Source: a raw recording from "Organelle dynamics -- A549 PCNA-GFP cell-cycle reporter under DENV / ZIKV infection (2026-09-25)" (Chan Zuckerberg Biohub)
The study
Live A549 human lung adenocarcinoma cells, endogenously tagged with PCNA-GFP and seeded at 70,000 per well, were filmed uninfected (well C2) or infected with Dengue (C3) or Zika virus (C4) at MOI 5, on the mantis label-free and light-sheet microscope. There are 33 fields per condition.

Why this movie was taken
It is one field of the uninfected control, a comparison for the infected wells; it was not chosen for any event and may be uneventful. Left panel: PCNA-GFP fluorescence (white), a reporter of DNA replication foci in S phase. Right panel: label-free phase of the same field, one plane. 91 frames, 30 min apart, from 3 h to 48 h after the other wells were infected; no virus was added here. 0.227 µm per pixel. The fluorescence is a projection that may not span the cells' whole depth, reduced in size, shown at gamma 0.55 with fixed contrast; the brightest parts can saturate. Bleaching, drift and focus are not corrected. The virtual-stain channels are not shown. Fields of one well can overlap, so they are not independent replicates.

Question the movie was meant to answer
Without infection, how do PCNA signal, cell division and cell appearance behave over about two days?

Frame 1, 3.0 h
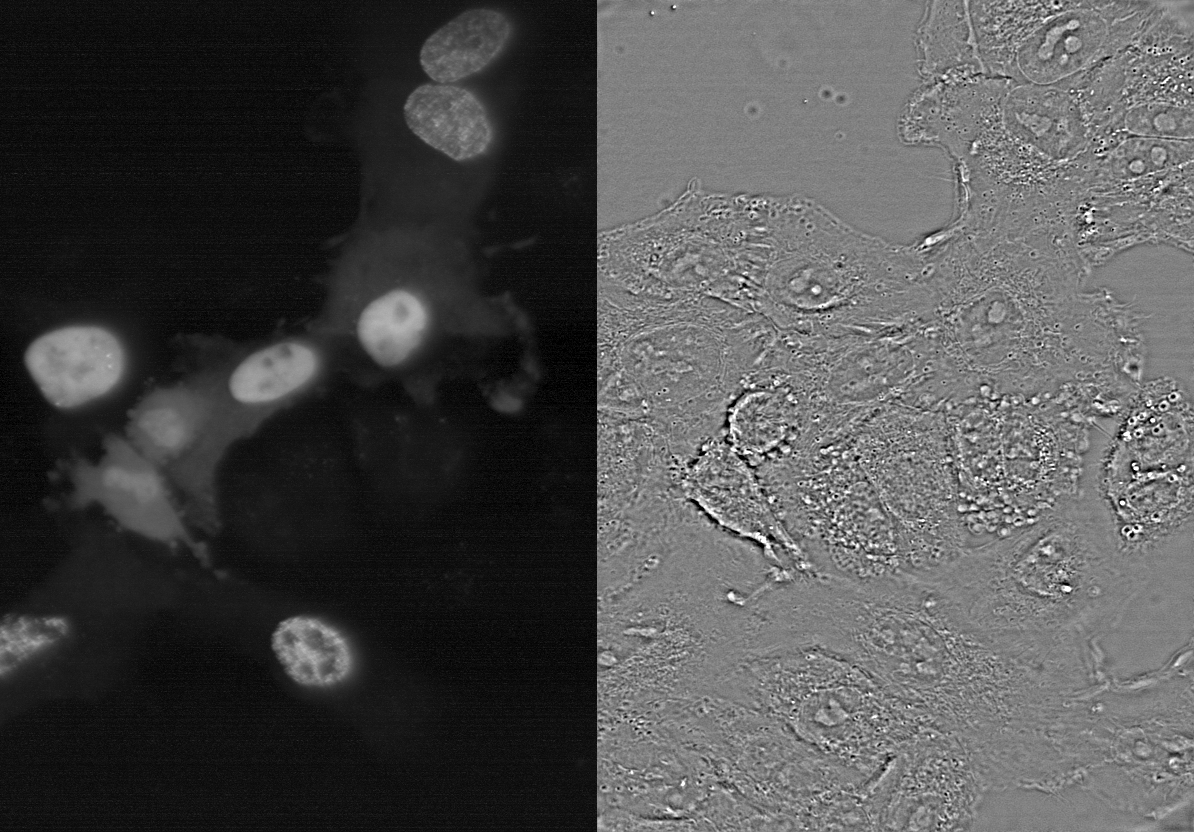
A549 cells, an epithelial line from a lung adenocarcinoma, spread here as a patchy sheet with open gaps into which they can still migrate and divide. PCNA is the ring-shaped clamp that holds DNA polymerases on the template. It is diffuse in the nucleus in G1 and G2, and gathers into foci at replication sites during S phase, so its pattern reports cell-cycle position. As the uninfected control, this field probes how cycling, division and appearance run over two days without virus.

The population is unsynchronised. The two touching nuclei at the upper edge of the sheet carry fine foci, as expected in S phase, and two lower nuclei have coarser, patchy foci around dark nucleoli, so they are also replicating, though coarseness alone does not say how far into S they are. The large nucleus at the left holds a few bright peripheral spots on a diffuse background, which suggests the very end of S. Two other nuclei are smooth except for dark nucleoli, so they are in G1 or G2. Two small neighbouring cells have PCNA through their cytoplasm, weak nuclear enrichment and thick, retracted edges; they may be daughters of a recent division still re-importing PCNA, or stressed cells. Many cells seen in phase lack clear GFP, so probably only some express detectable tagged PCNA, and the reporter samples part of the sheet. Some unlabelled cells are packed with vesicles or droplets even without virus.

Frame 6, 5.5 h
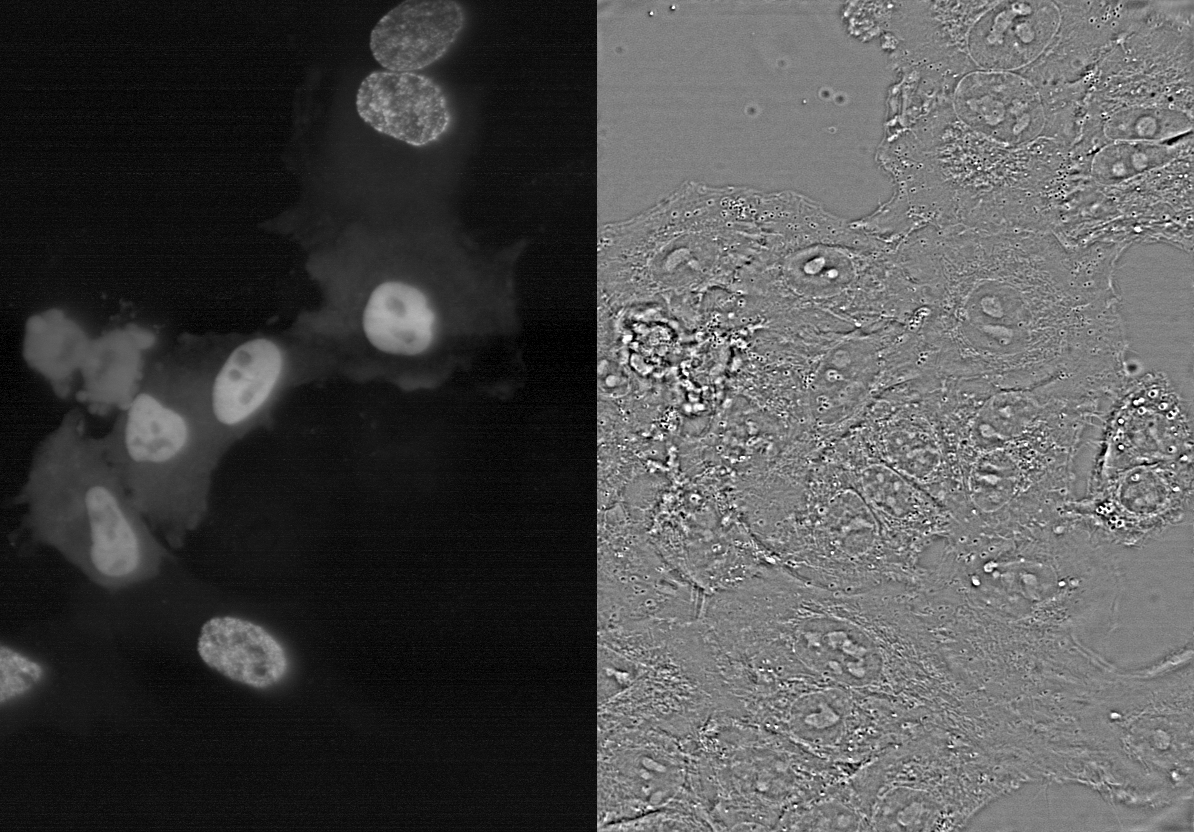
The large nucleus at the left finished interphase and divided. Its few peripheral PCNA spots dwindled to a single faint one by 4.0 h, leaving an almost smooth, G2-like nucleus. At 5.0 h PCNA filled the whole angular cell, so the nuclear envelope had broken down and let the unbound clamp mix with cytoplasm. At 5.5 h two thick, blebbing lobes with PCNA throughout show cytokinesis under way, the daughters not yet having re-imported it. If those spots were the last replication foci, G2 lasted only about 1 h, short but possible; in HeLa it averages about 2 h [PMC3447815].

The two small cells at 3.0 h now look like daughters, not stressed cells: within 30 min PCNA concentrated in their nuclei, and they flattened with smooth, G1-like nuclei. A weakly labelled neighbour rounded up at 3.5 h and probably divided, with two nuclei there by 4.5 h.

The upper touching pair and the lower nuclei keep their foci, so S phase continues, with foci brightening in the lower member of the pair.

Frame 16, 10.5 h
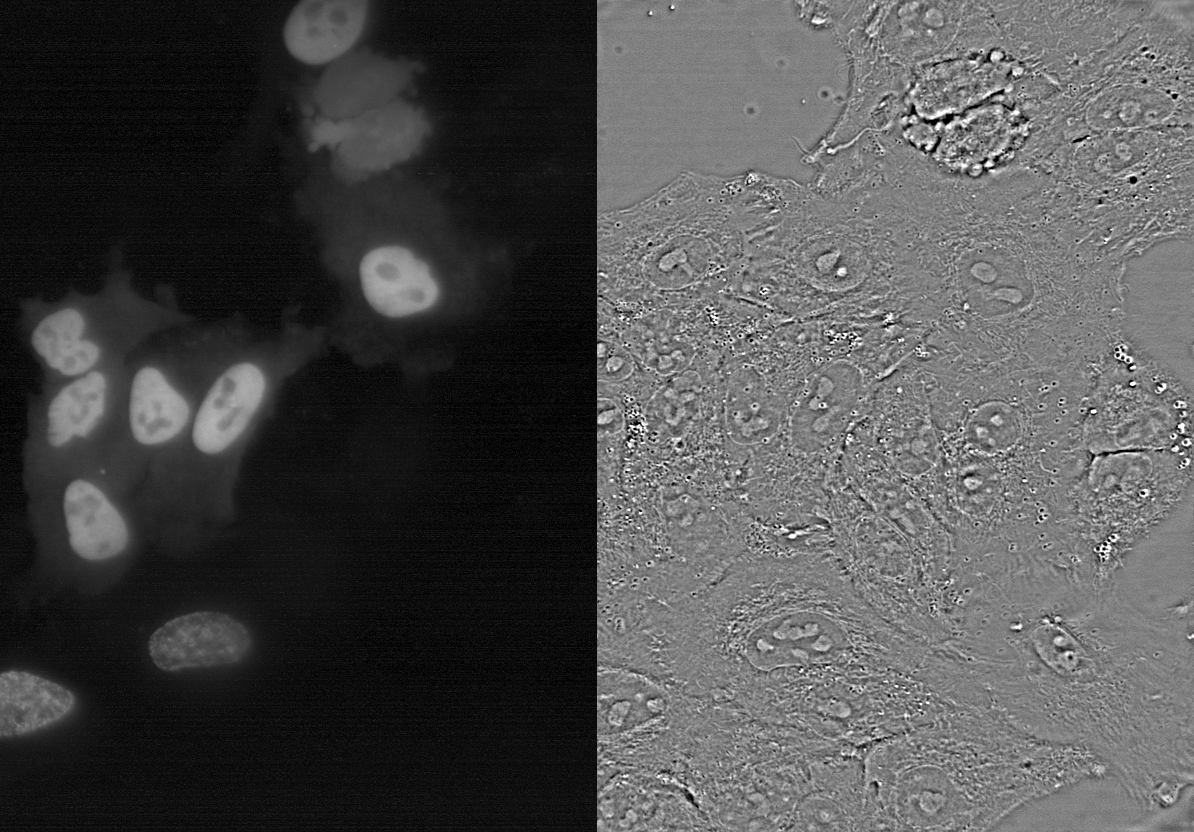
The upper touching pair leaves S phase in sequence, and one cell goes on to divide. In its lower member, the foci become fewer and brighter by 7.0 h, the late-S pattern, and only tiny peripheral specks remain at 8.0 h before the nucleus turns smooth. At 10.0 h that cell is round, with PCNA dispersed except for a dark bar where aligned chromosomes exclude it, as in metaphase; at 10.5 h two thick, blebbing lobes with PCNA throughout show cytokinesis. Its G2 lasted roughly 1.5 to 2 h, and metaphase to cleavage took no more than 30 min between frames. The upper member lags: bright, coarse foci at 9.0 h, few at 9.5 h, smooth at 10.5 h, so it has probably entered G2.

The left-hand daughters re-imported PCNA by 6.5 h and flattened; their lobed nuclei remain free of foci, consistent with G1, as do their smooth neighbours.

Both lower nuclei still hold foci, now finer and more evenly spread, so they are still replicating more than 7 h on. One roughly halves in brightness between 9.0 and 9.5 h while its neighbours do not change, arguing against general bleaching; lower PCNA or a local focus change could explain it.

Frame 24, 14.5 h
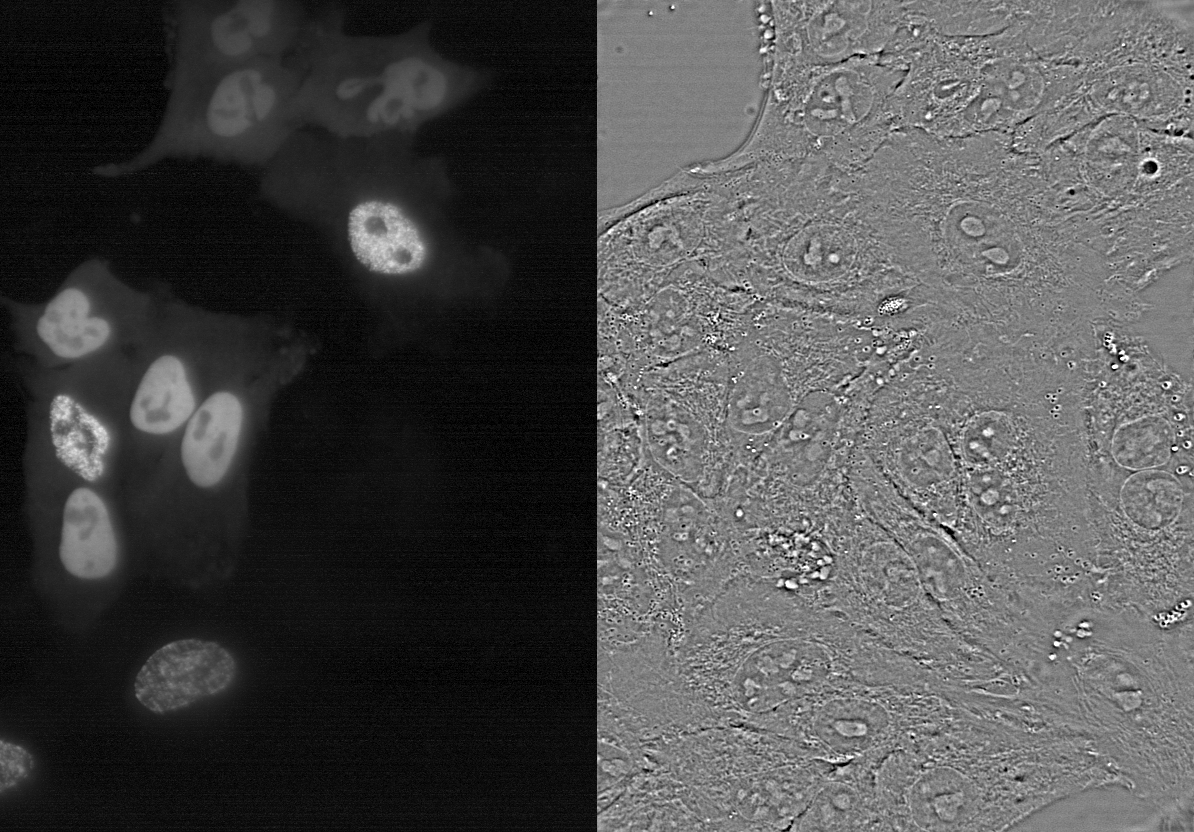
Two cells cross from G1 into S phase as they load PCNA onto chromatin at newly fired origins. The nucleus below the dividing pair is smooth at 11.0 h, shows its first foci at 11.5 h and is full of them by 12.0 h, so its earlier smoothness was probably G1. One lobed nucleus, a left-hand daughter, switches between 12.5 and 13.0 h, about 7.5 h after cytokinesis. Its sister stays smooth, so G1 length can differ even between sisters.

The upper cell in cytokinesis flattens by 11.0 h and its daughters re-form PCNA-enriched nuclei. One has a lobed nucleus with a small outlying body that by 13.5 h is joined to it by a thin neck, so a nuclear bud or bridge left by imperfect segregation is more likely than a separate micronucleus. The upper member of that pair also goes through mitosis: PCNA floods its flat cell at 11.5 h, the cell is round and blebbing at 12.0 h, and a lobed, PCNA-enriched nucleus has re-formed by 12.5 h. Its G2 lasted only about 1 h; any sister lies outside the field.

The lower nuclei have held foci for 11.5 h: either S phase is slow there or part of the pattern is not replication. The sheet meanwhile spreads into its gaps.

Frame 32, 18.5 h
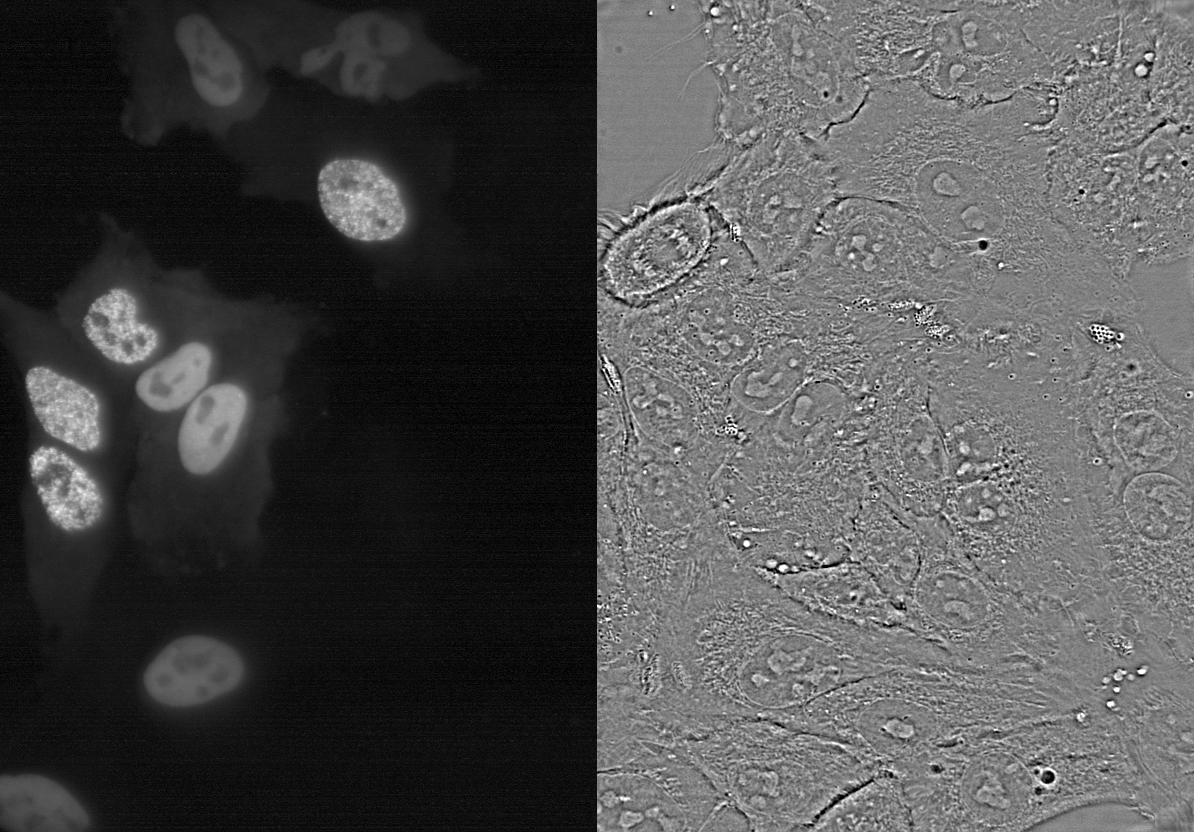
S phase ends in the two lower nuclei while two more cells enter it. In one lower nucleus, PCNA gathers into fewer, brighter foci by 16.0–16.5 h and is diffuse by 17.0 h; its partner at the field edge follows by 18.0 h. This ordered ending supports slow replication rather than a non-replication pattern: S phase lasted at least 13 h, and both are now probably in G2.

The upper lobed nucleus of the left group loads PCNA onto chromatin between 16.0 and 16.5 h, and the lowest of that group between 17.0 and 18.0 h. New foci start coarse and become finer and denser, so coarseness alone does not mean late S here. The central pair remains smooth, probably in a longer G1. The upper S-phase nucleus enlarges, consistent with growth during replication.

Cells without detectable PCNA-GFP divide too: several round up and re-flatten, and one at the left edge now shows two separated chromatin bands, as in anaphase.

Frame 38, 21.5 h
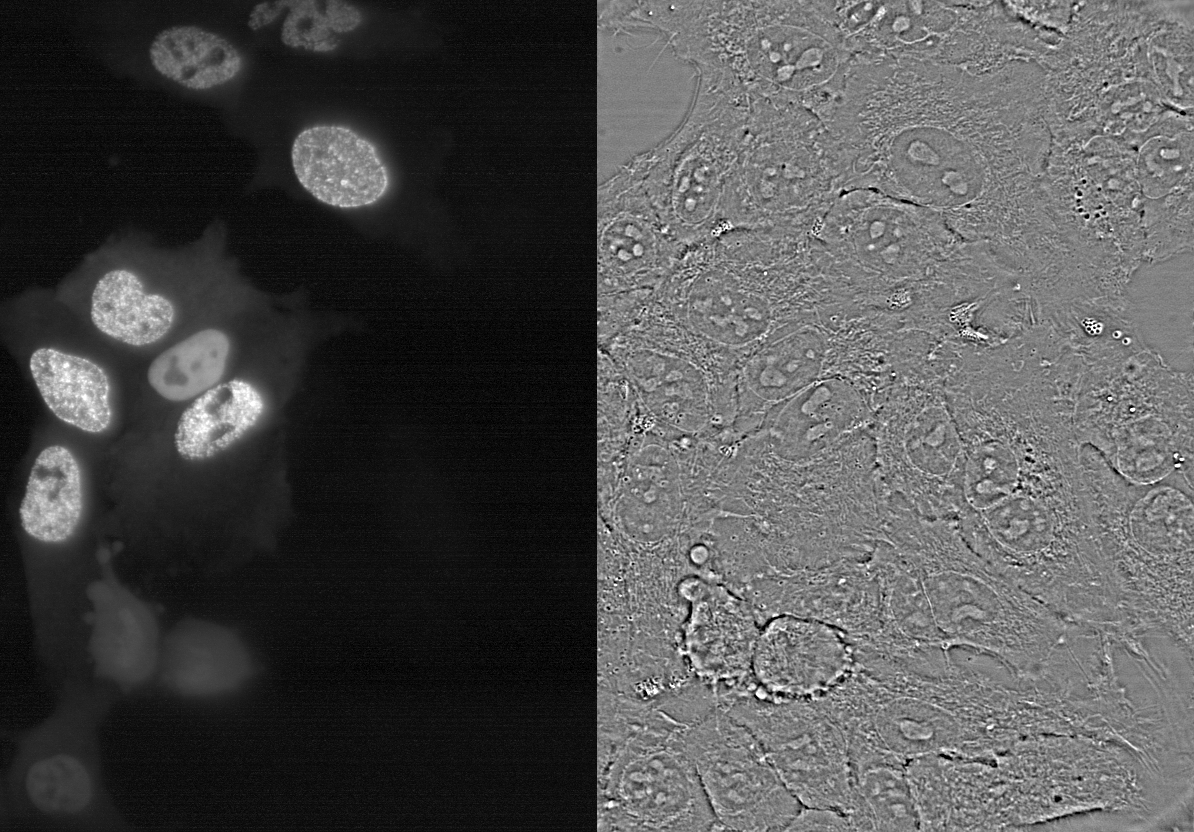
The two lower cells now divide, confirming that their smooth nuclei were in G2. The edge cell left S phase second but enters mitosis first: its PCNA disperses at 20.0 h as it rounds up, it blebs at 20.5 h, and a small PCNA-enriched nucleus appears by 21.0 h. The other keeps a smooth nucleus until 20.5 h, fills with PCNA at 21.0 h and is two blebbing lobes in cytokinesis at 21.5 h. G2 therefore lasted about 2 h in one and nearly 4 h in the other.

Both upper nuclei, probably the daughters from 10.5 h, gain foci in the same interval, between 18.5 and 19.0 h, giving each a G1 of about 8.5 h. In the lobed one the outlying bud gains foci too, so its DNA replicates with the main nucleus and any segregation error did not block S-phase entry. One central nucleus also loads PCNA between 18.5 and 19.0 h, while its neighbour stays smooth.

The upper S-phase nucleus now concentrates PCNA at its rim and in a few brighter foci, suggesting mid-to-late replication. The unlabelled anaphase cell has flattened, leaving two small nuclei.

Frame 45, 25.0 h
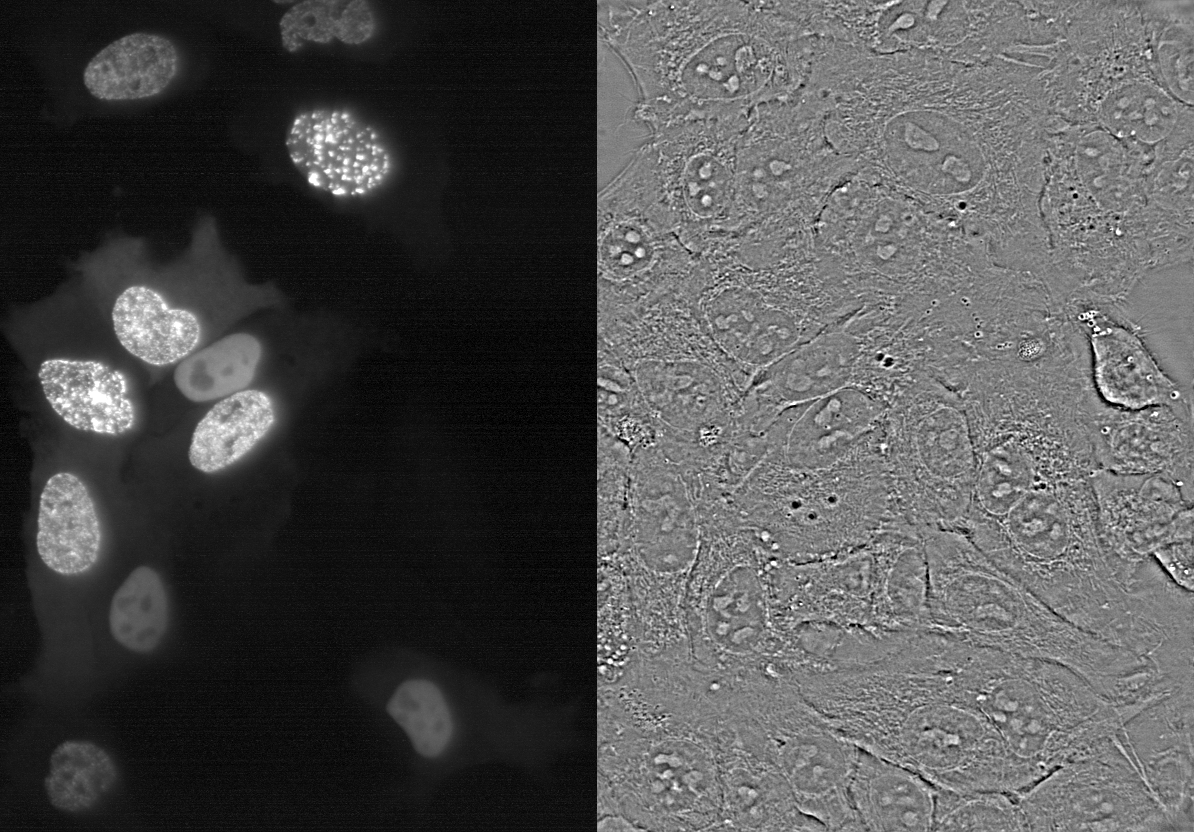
The upper S-phase nucleus reaches late replication. Its PCNA is finely spread with a rim until about 23.0 h, then gathers into fewer, larger foci, discrete and bright by 25.0 h, as expected when late-replicating, often heterochromatic, domains are copied in clusters. It has held foci since 11.5 h, so S phase has lasted at least 13.5 h, as in the two lower cells. The leftmost nucleus of the left group, the first of them to enter S, also coarsens and gains a bright cluster, while later entrants stay fine and dense. One central nucleus remains smooth, consistent with prolonged G1 or quiescence.

The daughters from 21.5 h regain PCNA-enriched nuclei by 22.0 h, flatten and remain free of foci, consistent with G1. The right-hand one migrates away from its sister. The small lower-edge nucleus born at about 20.5 h gains foci by 24.5–25.0 h, so it enters S after a G1 of only about 4 h, the shortest so far.

At the right edge, cells without detectable PCNA-GFP divide twice in quick succession: one rounds up at 22.5 h and has split by 23.0 h, and a neighbour is round at 23.5 h and divided by 24.0 h.

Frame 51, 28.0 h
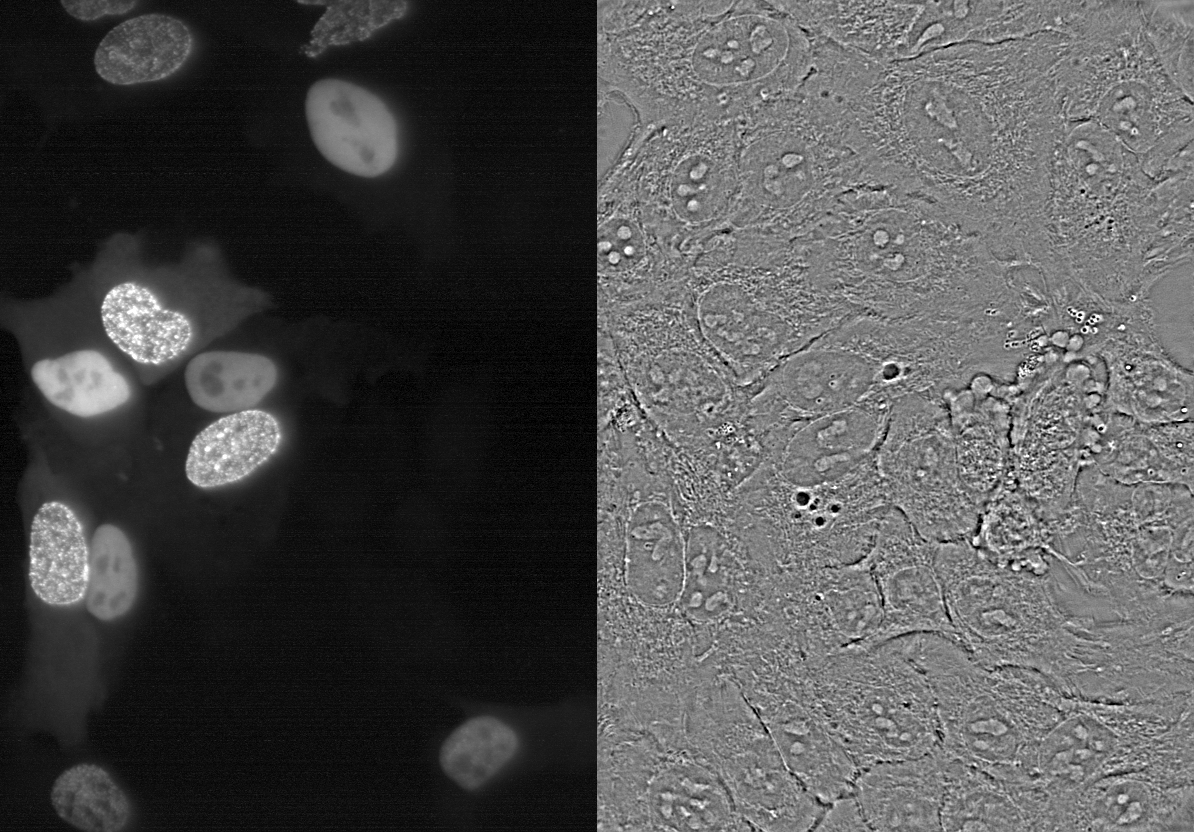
Two more cells finish DNA replication, and their S phases are similar in length. The upper nucleus loses all its large foci between 25.0 and 25.5 h, about 14 h after entry, keeps a speck or two to 26.0 h and is still smooth at 28.0 h, so its G2 has lasted at least 2.5 h. The leftmost nucleus peaks in coarse foci at 26.0 h, keeps only a few peripheral spots at 26.5 h and is smooth by 27.5 h, roughly 14 h after entry. A brief stage with a few peripheral spots on a diffuse background therefore marks the very end of S phase.

The central S-phase nucleus and its lobed neighbour resolve into more discrete foci as S phase progresses, while the other central nucleus stays smooth and slowly dims, losing about 30% of its nuclear PCNA since 19.0 h.

A large, barely labelled cell, apparently binucleate at 25.0 h, retracts at 27.0 h, rounds up by 27.5 h and forms three blebbing masses by 28.0 h. This suggests multipolar division, probably from extra centrosomes, though an overlapping neighbour could contribute the third mass.

